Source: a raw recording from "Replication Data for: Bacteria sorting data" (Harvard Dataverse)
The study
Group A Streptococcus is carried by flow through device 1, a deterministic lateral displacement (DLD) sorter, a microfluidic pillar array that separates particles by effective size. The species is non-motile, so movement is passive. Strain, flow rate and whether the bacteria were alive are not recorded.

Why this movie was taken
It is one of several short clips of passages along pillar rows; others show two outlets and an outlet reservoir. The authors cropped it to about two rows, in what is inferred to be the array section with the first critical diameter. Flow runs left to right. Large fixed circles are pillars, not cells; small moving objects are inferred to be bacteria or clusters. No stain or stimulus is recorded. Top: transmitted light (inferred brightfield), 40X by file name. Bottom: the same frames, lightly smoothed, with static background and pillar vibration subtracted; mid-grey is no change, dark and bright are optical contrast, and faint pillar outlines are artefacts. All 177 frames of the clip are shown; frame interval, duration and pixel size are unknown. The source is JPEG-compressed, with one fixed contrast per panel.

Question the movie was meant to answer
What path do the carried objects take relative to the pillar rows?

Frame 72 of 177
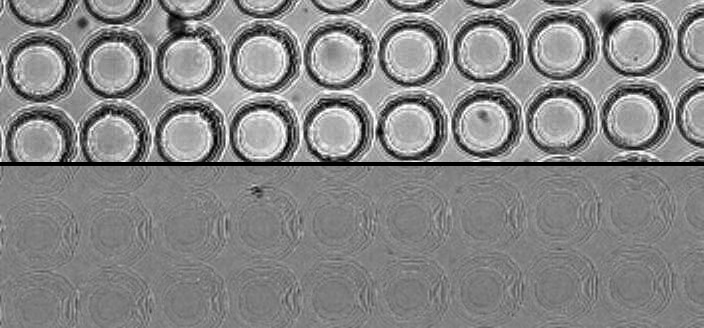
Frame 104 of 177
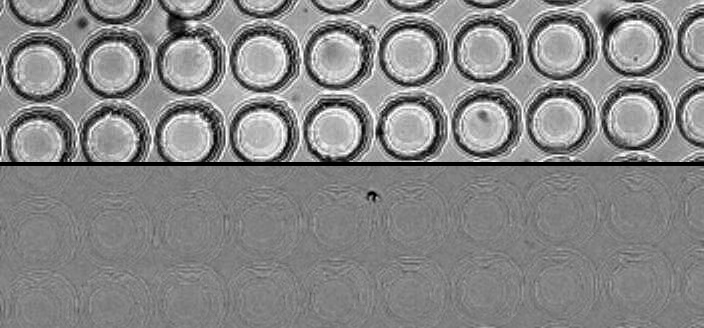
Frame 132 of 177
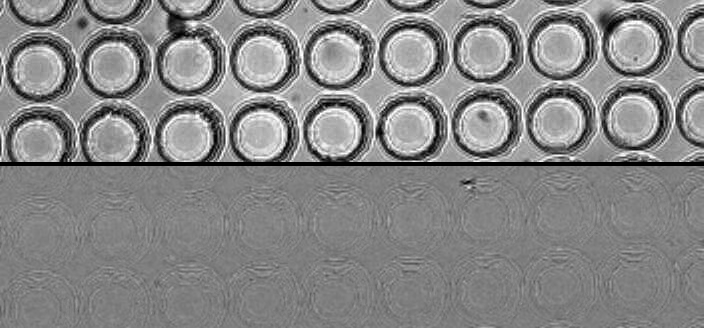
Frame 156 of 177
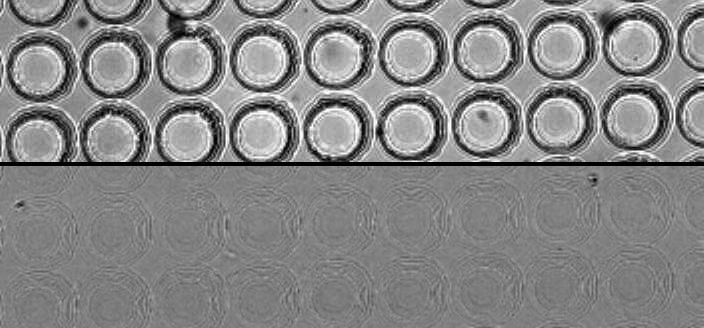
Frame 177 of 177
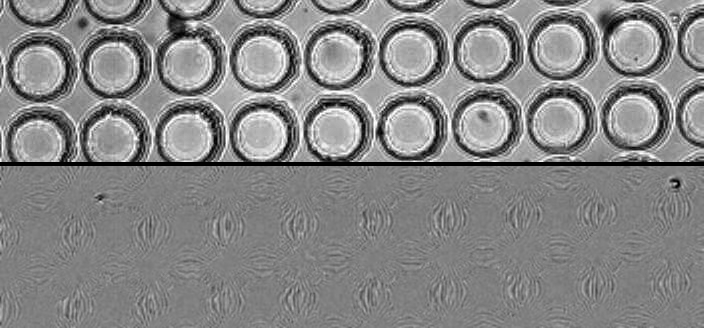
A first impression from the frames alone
Gap depth, not crest height, shows the object regaining height relative to the row. In the sampled frames the object's dip, corrected for row tilt, is deepest behind the third pillar and shallowest behind the eighth, a change of roughly a tenth of a pillar spacing by eye, although the crest heights barely differ. Streamlines are known to crowd together in a constriction and spread in a widened gap. The crest therefore compresses differences in streamline, and the gap magnifies them. A point-like streamline follower in a uniform array should only lose height relative to the tilted row until it crosses, so a net gain suggests migration across streamlines, from wall push-off, rotation of a non-spherical object, or a local flow defect. This weakens steady crest height as the main evidence for bumping and offers the gap path as a more sensitive test. The deep dip behind the ninth pillar shows that the gain is not permanent.

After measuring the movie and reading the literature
A bacterial cluster sags unevenly between pillars
A small object, probably a bacterial cluster, skimming over a row of pillars sagged by a different amount in each gap, by up to an eighth of a pillar spacing, which a purely flow-following speck should not do and which fits the ordinary pushing by which such sorters work.

A deterministic lateral displacement array sorts by pushing objects above a critical size, at each pillar, off the streamline that would carry them into the next lane. The finding says one object, probably a Streptococcus cluster, sags less in later gaps although it clears every pillar at the same height, and so has changed streamline. What could not be tested comes first: there are no beads of known size, depth is unseen, and the flow was modelled rather than measured.

The measurement holds for the one object concerned. It sits 20.1 px above the row's centre line behind the third pillar and 29.6 px behind the eighth, a change of 0.127 pillar spacings, while crests spread by 2 px. Noise is about 0.35 px. Pillar positions and baseline do not produce it; a centroid from bright pixels shrinks it but keeps both extremes.

'Regaining' is weaker. The heights fall, rise and fall again, and a rising run as long occurs in a fifth of random orderings. All four other objects in three movies also rise between some gaps, but by smaller amounts, and only one has a comparable run.

In a two-dimensional Stokes model, flux differences are three to 3.4 times wider in the gap than over the pillar, and a passive tracer only loses height. All five objects show label rises that a tracer cannot make, for three assumed pillar radii. Staying with the row is what displacement mode means, so this is expected. The claim that gap depth is the better meter is only partly supported: dips vary clearly more than crests in three of five objects, and crest and gap labels correlate from 0.15 to 0.88, with one object offset by 0.24 throughout. The gap does not simply magnify the crest.

The cause is untested. The image changes shape and orientation from pillar to pillar, and crest speed tracks the next dip in this object (r=0.74) but not in three of the other four. Image extent explains dips weakly. Dark material lies above pillar 3 and beside pillar 9, unmentioned by the first reader. As a full-depth block, the one at pillar 9 could produce the shallow eighth dip, but the one at pillar 3 would lift the object, not drop it.

Nearest in print is PMC5052630, where red cells leave single lanes through their own dynamics. The source paper could not be read. What remains is a small, sound measurement of known behaviour. Beads in a clean row would separate tumbling from debris.

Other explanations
Local flow defect from dark material (about 25% as a contributor). For: a blob sits in the lane just above pillar 3 (x about 170-190) before the deepest dip and another at the upper left of pillar 9. A full-depth blob at pillar 9 lifts the modelled gap-8 path from 28.3 to 35.4 px for a fixed crest, and A's gap-8 label falls from 0.23 to 0.09, so the last step of the 'gain' may be this. Against: a blob over pillar 3 in the model makes gap 3 shallower (36.4 or 37.8 px), the opposite of what is seen; the object crosses pillar 3 without a stop, though at its lowest crest speed (4.6 v 5.1-7.7 px/frame). Depth of the material is unknown, so it is not excluded.
Pillar-to-pillar geometry (about 5%): centres straight within 0.7 px; three objects over what looks like the same pillars (inferred from a matching defect) do not significantly share dips: D-E r=0.00, D-F 0.53 (p=0.14), E-F 0.48 (p=0.19). Two moderate positive values with n=9 leave a small shared part possible.
Passive streamline following (under 5%): would lose 0.04 of the flux per pillar and cross; contradicted in 5 of 5 objects under the model.
Centroid or focus error, or depth change (about 10% for most of the effect): the bright-pixel centroid shrinks the range but keeps both extremes.
Chance ordering of the steps: not excluded (20% of shuffles). Only variation, not progressive regain, is established.

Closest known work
Nearest, PMC5052630 (opened, passages): follows the centre of mass of red cells through DLD arrays in experiment and simulation, ties lane changes to cell dynamics such as tumbling, and says changing effective radius makes prediction from particle-free flow impossible. Same: non-spherical objects do not keep one streamline. Differs: red cells, lane swapping; no gap-versus-crest comparison in the passages read. Left as new: per-gap depths for five objects, probably bacterial clusters, and the modelled threefold gap magnification.
PMC11946269 (opened, passages): near-critical 3 um beads cross streamlines, mostly displace and sometimes zigzag, with unstable tracks. Differs: beads, I-shaped pillars.
PMC13118485 (opened, passages): some shapes move chaotically in DLD, aggregates can change shape; cites a Lab Chip 2026 paper on sorting bacterial clusters (not available here). Differs: outlet statistics of microspheres.
PMC12113680 (opened, passages): displacement, zigzag and irregular mixed modes. Differs: inverse-L pillars.
PMC6110767 (not opened, abstract): flow lanes visualised in sieve-based devices.

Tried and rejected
Pillar misplacement (centres straight within 0.7 px). Shared gap-by-gap pattern over the apparently same pillars (r 0.00-0.53, none significant). Crest height as predictor of the next dip in A (r=-0.16); dip before as predictor of the next crest in A r=0.74 but C 0.22, D -0.12, E -0.73, F 0.29, so not general. Vertical extent as predictor of dip (r=0.55, n=9). Blockage over pillar 3 as cause of the deep dip (model gives the wrong sign). Gap as a pure magnifier of the crest label (labels correlate 0.15-0.88 across objects). A first flow model let flow bypass the array (gap flux 0.35) and was discarded; the periodic one gave 1.00 and 0.040-0.041 per pillar. Object B in the main movie covers one full gap only (25.3 px v 26.2 for A).

